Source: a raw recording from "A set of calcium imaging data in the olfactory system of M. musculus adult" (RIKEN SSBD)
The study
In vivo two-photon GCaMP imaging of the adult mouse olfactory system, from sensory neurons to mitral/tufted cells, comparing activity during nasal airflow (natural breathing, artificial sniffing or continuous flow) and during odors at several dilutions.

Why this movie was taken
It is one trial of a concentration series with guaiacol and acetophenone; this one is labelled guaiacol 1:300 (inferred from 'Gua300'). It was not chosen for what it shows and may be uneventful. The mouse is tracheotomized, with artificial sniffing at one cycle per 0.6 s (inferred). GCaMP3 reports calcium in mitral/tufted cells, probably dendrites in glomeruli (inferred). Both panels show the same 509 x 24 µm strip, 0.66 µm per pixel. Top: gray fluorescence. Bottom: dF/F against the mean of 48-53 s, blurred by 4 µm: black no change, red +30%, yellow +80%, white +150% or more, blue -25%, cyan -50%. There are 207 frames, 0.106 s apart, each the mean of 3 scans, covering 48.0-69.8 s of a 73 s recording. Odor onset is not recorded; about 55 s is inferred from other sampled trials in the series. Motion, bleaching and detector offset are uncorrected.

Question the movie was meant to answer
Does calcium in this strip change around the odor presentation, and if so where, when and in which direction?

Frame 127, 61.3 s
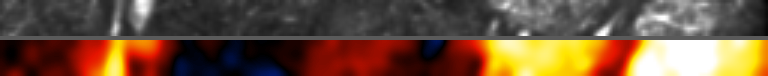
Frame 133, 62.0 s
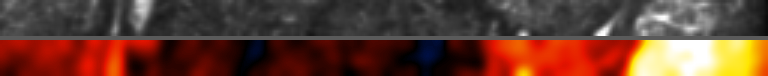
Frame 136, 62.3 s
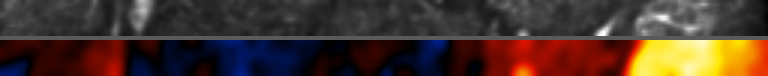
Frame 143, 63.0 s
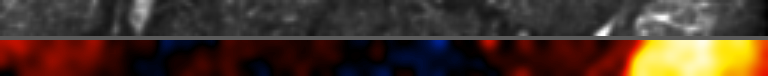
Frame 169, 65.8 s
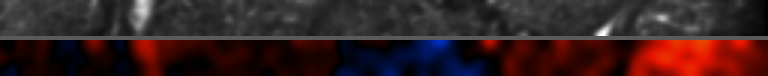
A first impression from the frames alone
Adjacent glomeruli end the same odor response seconds apart, and the later one declines in shrinking sniff-locked steps. Frames: the first glomerulus falls from about 95% to 35% between 61.3 and 62.0 s and is near 8% by 63.0 s. The second keeps cresting every 0.6 s, with crests falling from about 119% at 63.1 s to 30% at 66.7 s. Crests that recur on every sniff argue against simple slow GCaMP3 decay. Inference: the second probably reads out lingering guaiacol through a more sensitive receptor, so the offset of a glomerulus may report odor concentration as it clears. The summary's dose dependence across trials (longer at higher concentration) supports this.

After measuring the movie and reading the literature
Neighboring glomeruli end one smell seconds apart
In one mouse, two neighboring smell-processing units switched on together to guaiacol, but in the two strongest of four doses (one trial each) one switched off within about a second while the other kept pulsing with each artificial sniff for about 3 to more than 8 seconds; why is not known.

What cannot be tested comes first. No odor trace, breathing trace or sensory-terminal recording exists, doses stop at 1:8100, and there is one trial per dose in one mouse, run in descending dose order by file number. The cause of the effect is therefore open, and one test I added went against my earlier reading.

The effect itself is clear. In the 1:300 guaiacol trial two neighboring glomerulus-like territories respond together. G1 falls to half at 61.76 s; G2 at 64.51 s, with a ripple at the 0.6 s sniff period. The first reader's values are right. Clipping, motion, repeated frames and indicator decay do not produce it. The tail appears in 2 of 4 guaiacol trials, the two strongest, and in neither of the weaker two nor with acetophenone. At 1:100 G2 also sags during the odor, to a trough of 0.83, and regrows to 2.34 at 64.7 s. G1 is not fully silent: it keeps 0.15 and 0.10 above baseline at the two high doses, small beside G2.

Leftover odor read by a more sensitive glomerulus remains the likeliest single cause, about 50%. In its favor, G2's crest comes earlier with dose in 4 of 4 guaiacol trials, and its tail lags, -15 to -72 ms, are unlike the +50 ms seen with air alone. G2's early rise grows with dose.

Several measurements oppose it. If timing and size both followed falling concentration, a nearly extinguished G2 should fire later than it does at 1:8100. It does not: at mean 0.17 it lags -15 ms, the same as a full response of 2.4 at 1:8100, while a weaker acetophenone response lags +52 to +65 ms. Timing also drifts during steady presentation in 4 of 4 guaiacol trials. G2 never turns on before G1 in 5 of 5 trials. G1 is nearly full at 1:8100, and offset times do not fit one exponential. I withdraw the claim that crest timing retraces the dose curve. Slow shut-off in G2's own sensory neurons (about 25%) or persistent bulbar activity (about 15%) could keep odor-like timing as amplitude falls.

The nearest paper I opened reports prolonged and off responses in fly glomeruli after near-rectangular pulses. A mouse 'afterimage' paper could not be opened, nor the source paper. What remains new here is narrow: one pair, two high-dose trials, with sniff timing kept while amplitude declines in the one trial that decays to near baseline. Terminal imaging with a photoionization detector, doses in random order, and a switch to an odor-free line at odor end would decide.

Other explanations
1. Slow shut-off or recovery from overdrive in G2's sensory neurons (about 25%). For: dose dependence, sag and regrowth at 1:100 (1 of 1 such trial), odor-like timing kept while amplitude falls. Against: nothing measured here excludes it; untested.
2. Persistent bulbar activity or afterimage patterned by airflow (about 15%). For: only mitral/tufted signal is imaged; timing and amplitude dissociate. Against: odor-free airflow timing is +50 ms, tail -72 to -15 ms; but persistent activity might shift timing itself, so this is not decisive.
3. Release from lateral inhibition or OFF response (about 7%). For: G2 rises as G1 falls at 1:100. Against: G1 falls at 1:2700 and 1:8100 with no G2 tail; no sag at 1:300.
4. Indicator decay, motion, clipping, splicing (about 3%). Against: G1 decays in 0.3-0.4 s and G2 itself stops fast in 3 of 5 trials; see observation details.
Order confound across all: file numbers 18, 19, 21, 22 run from high to low dose, so time cannot be separated from dose.

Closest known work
Nearest opened: PMC5960692 (passages). Same: post-odor calcium responses that are prolonged in some glomeruli and off-type in others, in receptor axons and projection-neuron dendrites. Different: Drosophila, near-rectangular pulses checked by photoionization detector, no sniffing. Left as new: the same-field dose dependence (2 of 2 high, 0 of 2 low) with sniff timing, in one mouse.
PMC7073388 (passages opened): same-receptor glomerulus pairs have similar decay times; postsynaptic respiration-locked ripple. Here the pair diverges; receptors unknown.
PMC3578271 (passages opened): OFF responses, but in juxtaglomerular neurons.
PMC3610170 (passages opened): mitral/tufted imaging; post-odor responses can follow sniff bursts. Here sniff period is constant at 0.599 s.
PMC9352350 (passages opened): glomerular odor sensitivities; nothing on offsets found.
Patterson et al. 2013, PMC3761593 (not open; title from a reference list): bulbar representations 'persist as an odor afterimage'. Possibly closer; not compared.
PMC6397952 (abstract only): coding of concentration decreases.
Keyword reads without relevant matches: PMC6768483, PMC3626767, PMC8369031, PMC8275716, PMC4585128.

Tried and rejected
Crest timing as a concentration meter: contradicted by the amplitude mismatch and acetophenone. Single-exponential clearance: does not fit. Sensitivity ranking from onset: G1 leads by 0.03-0.10 s in 4 of 4 guaiacol trials and 0.49 s with acetophenone, so no support for a more sensitive G2. Method bias: a synthetic ripple of fixed lag on the measured 1:300 envelope returns a bias of at most -4.4 ms and SD up to 4.3 ms, far below the observed 46 ms change from late odor to late tail, but comparable to the change within the late tail. Bootstrap errors in a check cover image columns within a trial only. 1:8100: one landmark jumps 3.2 um at 55.6-55.9 s while the other stays within 0.1 um, so bulk motion is unlikely and local mismatch as tissue lights up is the probable cause (inference).

